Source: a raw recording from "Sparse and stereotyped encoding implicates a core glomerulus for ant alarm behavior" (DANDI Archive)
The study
The authors image odour-evoked calcium signals in the antennal lobe, the first smell centre of the brain, in living clonal raider ants (Ooceraea biroi). They ask how alarm pheromones are represented across its glomeruli and how alike this is between individuals.

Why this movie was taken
It is one of many recordings, from the unilateral alarm pheromone set, in which ants receive alarm pheromones or a paraffin oil control; it was not picked for what it shows. A worker (ant2-m4-d26-y2022, 97-104 days into adulthood; ObirOrco-QF2, 15xQUAS-GCaMP6s, ie1-DsRed) expresses GCaMP6s in olfactory sensory neurons, brighter when calcium rises. 3% 6-methyl-5-hepten-2-one is given from 2.3 to 7.3 s. Right lobe; up is lateral, right anterior, but the picture may be rotated or mirrored. Left panel: fluorescence, dim planes brightened. Right panel: largest rise among planes over the first two volumes, black 0% or less to white +150%; falls are not shown. 40 volumes, about 1.2 s apart, 0-47.18 s; 0.385 µm per pixel, each panel about 148 µm wide. Maximum projection of 8 of 33 planes (35-140 µm deep, 15 µm apart), so depth is lost and some glomeruli may be missed. Sideways shifts were corrected; depth drift and bleaching were not, and movement can cause speckle, patches or bright edges at right.

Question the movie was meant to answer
Does calcium in the antennal lobe change around the odour pulse and, if so, where, when and for how long?

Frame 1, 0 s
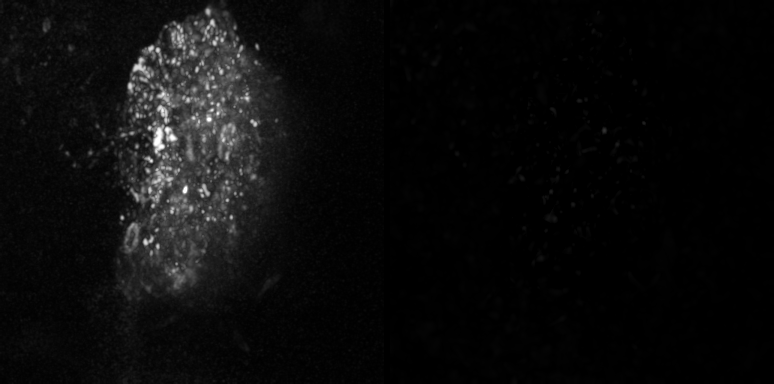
The olfactory sensory neurons of this worker carry odour information from the antenna into the antennal lobe, where their axons end in compact synaptic balls, the glomeruli. In insects generally, neurons expressing the same receptor converge on the same glomerulus, so an odour's identity is largely encoded by which glomeruli become active. Odorant binding opens receptor-Orco channels, the neurons fire, and calcium enters their terminals through voltage-gated channels; GCaMP6s reports that rise. Because the driver targets Orco neurons, the signal should reflect sensory input rather than local interneurons or projection neurons. The clonal raider ant has about 500 glomeruli, and in other work only a handful responded to its own alarm pheromones [PMC11265976], so a response here may be confined to one or a few small patches.

The lobe is now at rest, more than two seconds before the odour. Resting GCaMP6s outlines a dense, elongated neuropil, with bright granules crowded toward one side and a few small rings that are probably glomeruli with labelled terminals around their rims. This uneven brightness probably mixes indicator level, axon density and resting calcium, possibly with autofluorescent granules, so it does not show which glomeruli are active. The rise map holds only faint, scattered specks, none filling a glomerulus-sized patch. That is expected, since this volume is half of its own baseline, so these specks understate how much movement alone can produce.

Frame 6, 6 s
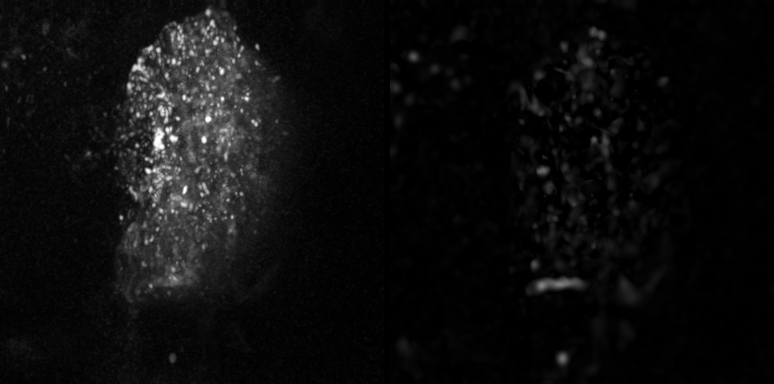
The medial end of the antennal lobe is moving as the odour arrives, and no sensory response in any glomerulus can yet be separated from that movement. The motion does not start with the odour: the medial third already changed between the two volumes taken before it, about as much as between the first volume and the one at odour onset, while the rest of the lobe stayed nearly fixed. A thin strip along the nominally medial border brightens in the volume starting at about 2.4 s. It gives way to a ring and a bright granule near 4 s, then returns as a weaker strip by 6 s. A glomerulus receiving steady input should fill the same compact patch from volume to volume.

Instead, the border changes outline, a labelled ring near it dims, and spots appear outside the neuropil, as expected if tissue moves in depth. Muscle contraction or haemolymph pressure could probably move the brain this way, with or without an odour. Terminals near the border may still be responding, hidden by the motion. Elsewhere the scattered specks reveal no recruited glomerulus, although the odour has been on for more than three seconds.

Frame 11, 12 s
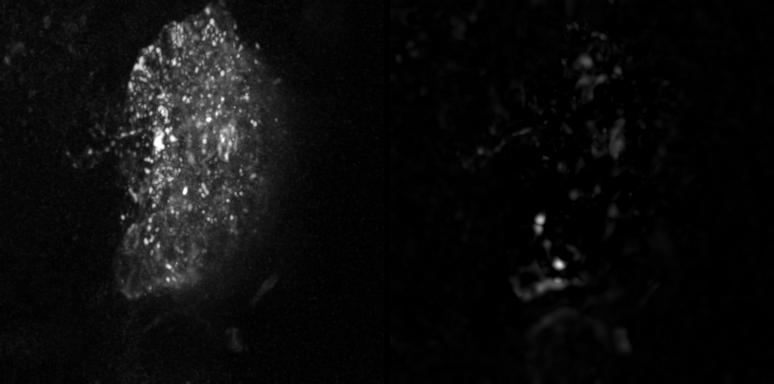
A small group of terminals on the nominally anterior side of the lobe begins to brighten just after the odour ends, the first change here that looks glomerular. Their fluorescence is flat through 7 s, then rises by about 7% near 8.5 s, 16% near 10 s and 22% by 12 s, while the lobe as a whole dims slightly. The same streaks seen at rest grow brighter in place, as calcium entering one glomerulus's terminals would make them do. The delay is not disqualifying: in this laboratory's ant recordings, calcium responses were not typically detected in the first five volumes, and peaks were measured in volumes 9 to 14, about 10 to 16 s at this movie's rate [PMC11265976]. A change of focus confined to this spot remains possible.

The medial border behaves quite differently. Its signal is nearly gone in the volume starting near 7 s, flares as rings and a granule near 8 s, disappears by 10 s and partly returns by 12 s. GCaMP6s decays over a second or more, and glomerular input should not flip between strip and ring, so tissue movement explains it better. A thin beaded process, probably an axon, also sharpens outside the posterior border near 11 to 12 s, which fits small depth movements.

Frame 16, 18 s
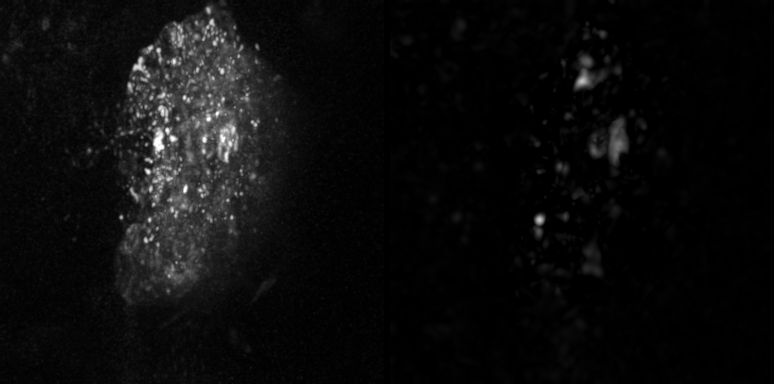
The anterior patch becomes the strongest glomerulus-sized signal in the lobe, reaching about 43% above its starting fluorescence by 18 s. It measures roughly 15 by 5 µm beside a fainter ring, and most of the neuropil stays near or slightly below baseline. A slow calcium rise in the terminals of one or two neighbouring glomeruli is now the likelier reading. The climb does not follow the lobe's volume-to-volume movements, and the lobe's own texture stays close to its resting pattern throughout. The medial border signal, by contrast, fades by 13 s, partly returns near 17 s and disappears again.

Other recordings of this odour support that reading: in another trial of this ant and in two other workers, a patch at the corresponding position also brightens gradually and is still raised at 14 to 19 s. Odour lingering in the airstream, or neurons that fire long after the pulse, could probably stretch the rise. Very local drift is not excluded, since no vehicle trial is available here.

A second, smaller patch toward the lateral end also strengthens from about 16 s, but its fluorescence rises by less than 20%. A pair of granules, raised since about 10 s, is too small to be a glomerulus. The beaded process beyond the posterior border dims somewhat, a sign that small depth movements continue.

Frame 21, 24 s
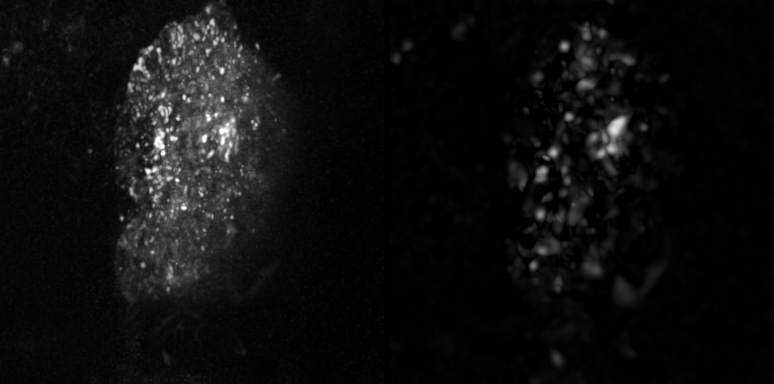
The antennal lobe makes its largest depth shift so far near 24 s, and the widespread brightening that comes with it does not look like odour-driven firing. Small speckles spread over much of the neuropil between 23 and 24 s, while a fibre outside the lobe and spots farther away brighten too. The lobe's medial outline changes, the long-lived granules lose intensity, and the beaded process, still clear at 21 to 22 s, is nearly gone. The medial border also flares at 19 and 22 s but not at 21 or 23 s, consistent with repeated tissue movement.

The anterior patch had already risen before this shift. Its fluorescence levels off at about 43 to 49% above baseline from 19 to 23 s, while its streaks and the texture of the surrounding lobe still resemble the resting state, so this shift cannot have produced that rise. At 24 s the patch's total fluorescence stays near 50%, but its lateral part brightens and the rest dims. That redistribution is probably focus, even though the rise map makes it look like a fresh increase. Calcium held high in one glomerulus for more than ten seconds after the odour remains the likelier source of the earlier climb.

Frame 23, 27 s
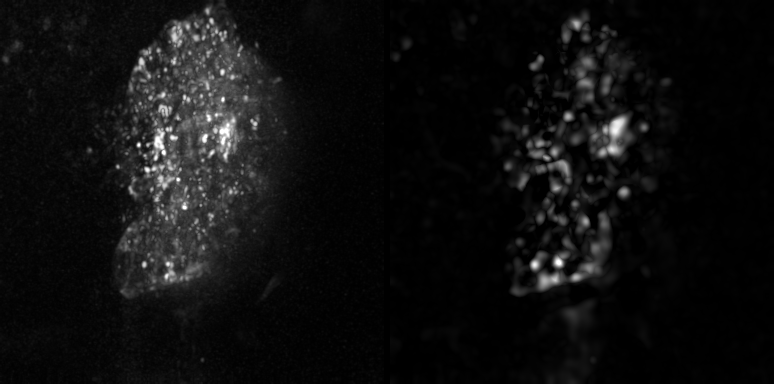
The antennal lobe does not return to its earlier depth after the shift that began at 24 s, and its medial end moves again by 27 s, so tissue movement explains most of the new apparent rise. The speckle persists at 25 and 27 s across neuropil and into spots beyond the posterior border. Because the rise map compares each volume with the first two, a lasting step in depth would look like lasting calcium elevation. By 27 s the medial border has sharpened into a crisp edge with bright granules and a strip curving up its anterior side, almost absent at 25 s, while the fibre outside the lobe thins and fades.

The anterior patch and its neighbouring ring keep nearly the same shape throughout, even as the medial border changes. The patch's total fluorescence is only slightly above its level before the shift, at about 50 to 54% over baseline, so the new depth has added little. Terminals in one or two glomeruli may still hold calcium raised after the odour. From here on, however, a brighter plane parked in focus could also help keep the patch bright, and the two can no longer be cleanly separated.

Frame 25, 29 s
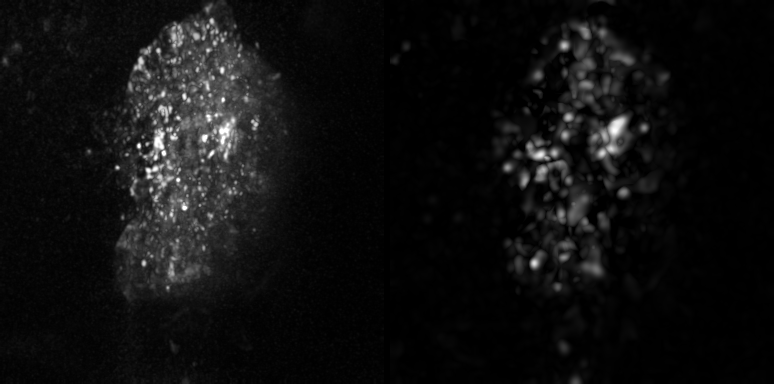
The medial end of the lobe shifts again, and its border signal collapses within about two seconds without any sign that its sensory terminals had been steadily active. The crisp edge and the strip up its anterior side break into fragments by 28 s and are mostly gone by 29 s. The fibre outside the lobe vanishes while new spots appear beyond the medial border, so the tissue is probably moving in depth there.

The anterior patch and its ring hardly change, so this movement affects the lobe unevenly, or the patch spans enough depth to tolerate it. A smooth, roughly glomerulus-sized patch in the middle of the lobe is faint at 28 s and clearer at 29 s. It is not new: the same patch was visible at 24 to 25 s, when the lobe shifted, and sank at 27 s as the medial edge sharpened. Coming and going with movement, and alongside the posterior cluster and lateral rim, it is more likely a dim plane entering focus than terminals in one glomerulus becoming spontaneously active. Its onset, more than 15 s after the odour, also makes a direct response improbable.

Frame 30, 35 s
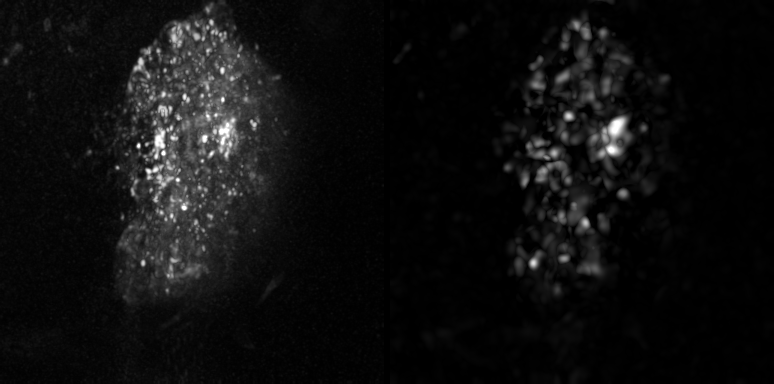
The antennal lobe keeps moving in depth, and that movement now reaches the anterior patch. The patch dims at 31 s, from about 57% to 44% above baseline, and is back by 33 s with almost the same outline and its ring intact. In that 31 s volume the lobe's texture swings partly back toward its starting pattern, a granule flashes near the middle of the lobe and the medial end rearranges. A brief change of focus therefore explains the dip better than terminals falling silent and refilling with calcium. The dip only returns the patch to its level before the 24 s shift, so focus may account for the last 10% or so of its brightness, while most of the rise remains even with the lobe nearer its original depth.

The mid-lobe patch lasts through 33 s, then weakens by 35 s as the lateral haze and posterior cluster also fade. Spontaneous activity in one glomerulus could last that long, but the shared fading favours drift. The small lateral patch has also sunk nearly to baseline by 35 s, either because its terminals recovered or because they left focus. A fibre beyond the anteromedial border also comes and goes.

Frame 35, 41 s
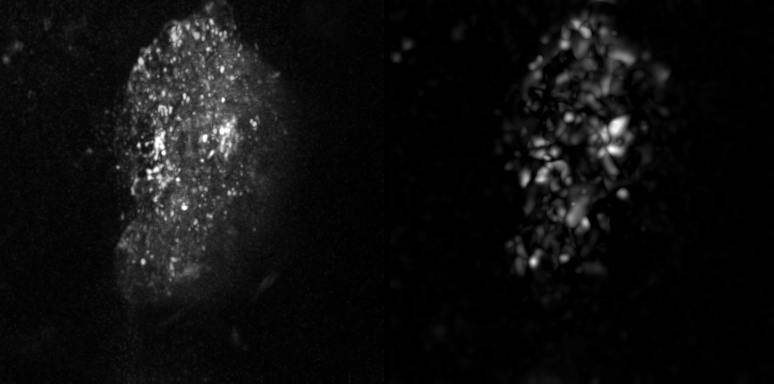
The lobe has largely settled into a shifted position, still with small depth movements, and no new sensory response can be made out. At 36 s it swings partly back toward its starting depth, as at 31 s. The granule beside the mid-lobe patch that flashed then flashes again in the same place, and the anterior patch dims again. Two such coincidences tie both signals to movement rather than to bursts of firing.

The anterior patch and its ring otherwise keep their outline through 41 s, with the patch at about 43 to 48% above baseline. Allowing for the slow dimming of the whole lobe, it neither climbs nor recovers. More than half a minute after the odour, such a plateau could mean calcium held high in one or two glomeruli or brighter axons parked in focus, probably some of both.

The mid-lobe patch strengthens somewhat at 36 s, weakens by 39 s, then returns longer and brighter at 40 and 41 s. Spontaneous activity in one glomerulus could wax and wane this way, but the anterolateral rim also brightens at 36, 40 and 41 s, so shared movement is likelier. A row of spots lines the medial border only at 39 s, too briefly for sustained glomerular input.

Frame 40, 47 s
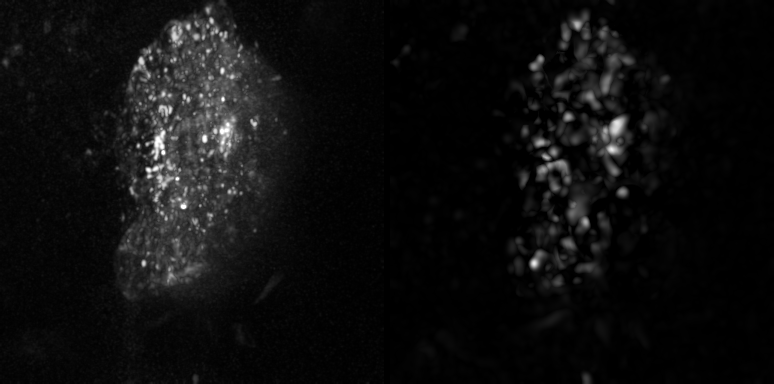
The lobe ends the recording still shifted, making small back-and-forth depth movements, and its olfactory terminals show no new response. The anterior patch and its ring, like the hooked posterior cluster, keep their outlines and nearly all their brightness to 47 s. The patch is still about 38% above its starting fluorescence, and roughly 50% above once the whole lobe's dimming is allowed for. Its sensory terminals have therefore not visibly recovered about 40 s after the odour. Such persistence is longer than expected for a 5 s pulse, so the shifted focus may be helping to hold it up.

The mid-lobe patch is bright at 42 s, weak at 44 s, brighter at 45 s and weaker again from 46 s. A strip nearer the lateral end tends to do the opposite, strongest at 44 and 46 s, as expected if two depths trade focus. The fibre beyond the anteromedial border also fades and sharpens, strengthening the motion reading for these signals.

Over the whole movie, the anterior patch is the one rise that follows the pulse, fills a glomerulus-sized area and precedes the large shift. A slow sensory response there is likely but not proven. Weak or brief input hidden by movement, or glomeruli outside the eight planes, could have been missed.

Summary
Olfactory sensory neurons carry odour information from the antenna to glomeruli in the antennal lobe, where firing lets calcium into their terminals and GCaMP6s brightens. At 0 s the resting lobe showed bright granules and a few rings, probably glomeruli with labelled rims. Its medial end was already moving before the odour, and from 2.4 s the medial border switched between strips, rings and granules. An anterior patch, roughly glomerulus-sized, stayed flat through the pulse, began to brighten near 8.5 s and reached about 43% above baseline by 18 s, while most of the lobe kept its resting texture and brightness. It had levelled off before the lobe made a large, lasting shift, probably in depth, near 24 s. Speckle then spread across the neuropil, and a mid-lobe patch came and went with further movement. The anterior patch dimmed briefly at 31 and 36 s, when the lobe swung partly back, but lasted to 47 s. A slow, sparse sensory response probably explains its early rise; focus changes probably explain most of what came after 24 s.

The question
The movie answers this in part. Calcium probably rose in one anterior glomerulus, perhaps with its neighbour: it was flat until about 7 s, began near 8.5 s, just after the odour ended, climbed until about 20 s and had not recovered by 47 s. In its favour, the rise filled the same streaks seen at rest, did not follow the lobe's volume-to-volume movements and preceded the large shift. A patch at the corresponding position also brightened in another trial of this ant and in two other workers given this odour. The delay fits this laboratory's practice of measuring peaks in volumes 9 to 14, about 10 to 16 s at this movie's rate [PMC11265976]. Against it, the climb is slow, recovery is missing and no vehicle trial was compared, so local drift is not excluded. How long calcium stayed high cannot be read after 24 s. The medial border flicker is movement. No early response during the pulse was found, but motion, a two-volume baseline and unsampled depths could hide one.

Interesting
1. The anterior glomerulus seems to respond late and for long. Lingering odour, slowly recovering neurons or a focus change holding it up are all possible. Confidence in a calcium origin for the early rise is moderate, and for the late plateau low. In one of the other workers the corresponding patch fell back almost to baseline by the end of the recording. Paraffin oil trials in this ant, a measured odour time course at the antenna, and a calcium-insensitive label in the same terminals would separate these.

2. The lobe's medial end moves throughout, beginning before the odour, and the whole lobe takes a lasting step near 24 s. Muscle activity, haemolymph pumping or slow settling of the preparation could cause this; nothing here ties it to the alarm pheromone. Confidence that it is movement is high, and in its cause low. Filming antennae and muscles across odour and vehicle trials would test this.

3. Bright granules crowd the posterior side at rest, and many persist throughout. They could be large axon terminals, indicator aggregates or autofluorescent deposits. Their presence is clear, their identity is not. Imaging unlabelled siblings, emission spectra, and GFP and synaptic antibody staining of the same lobe could identify them.

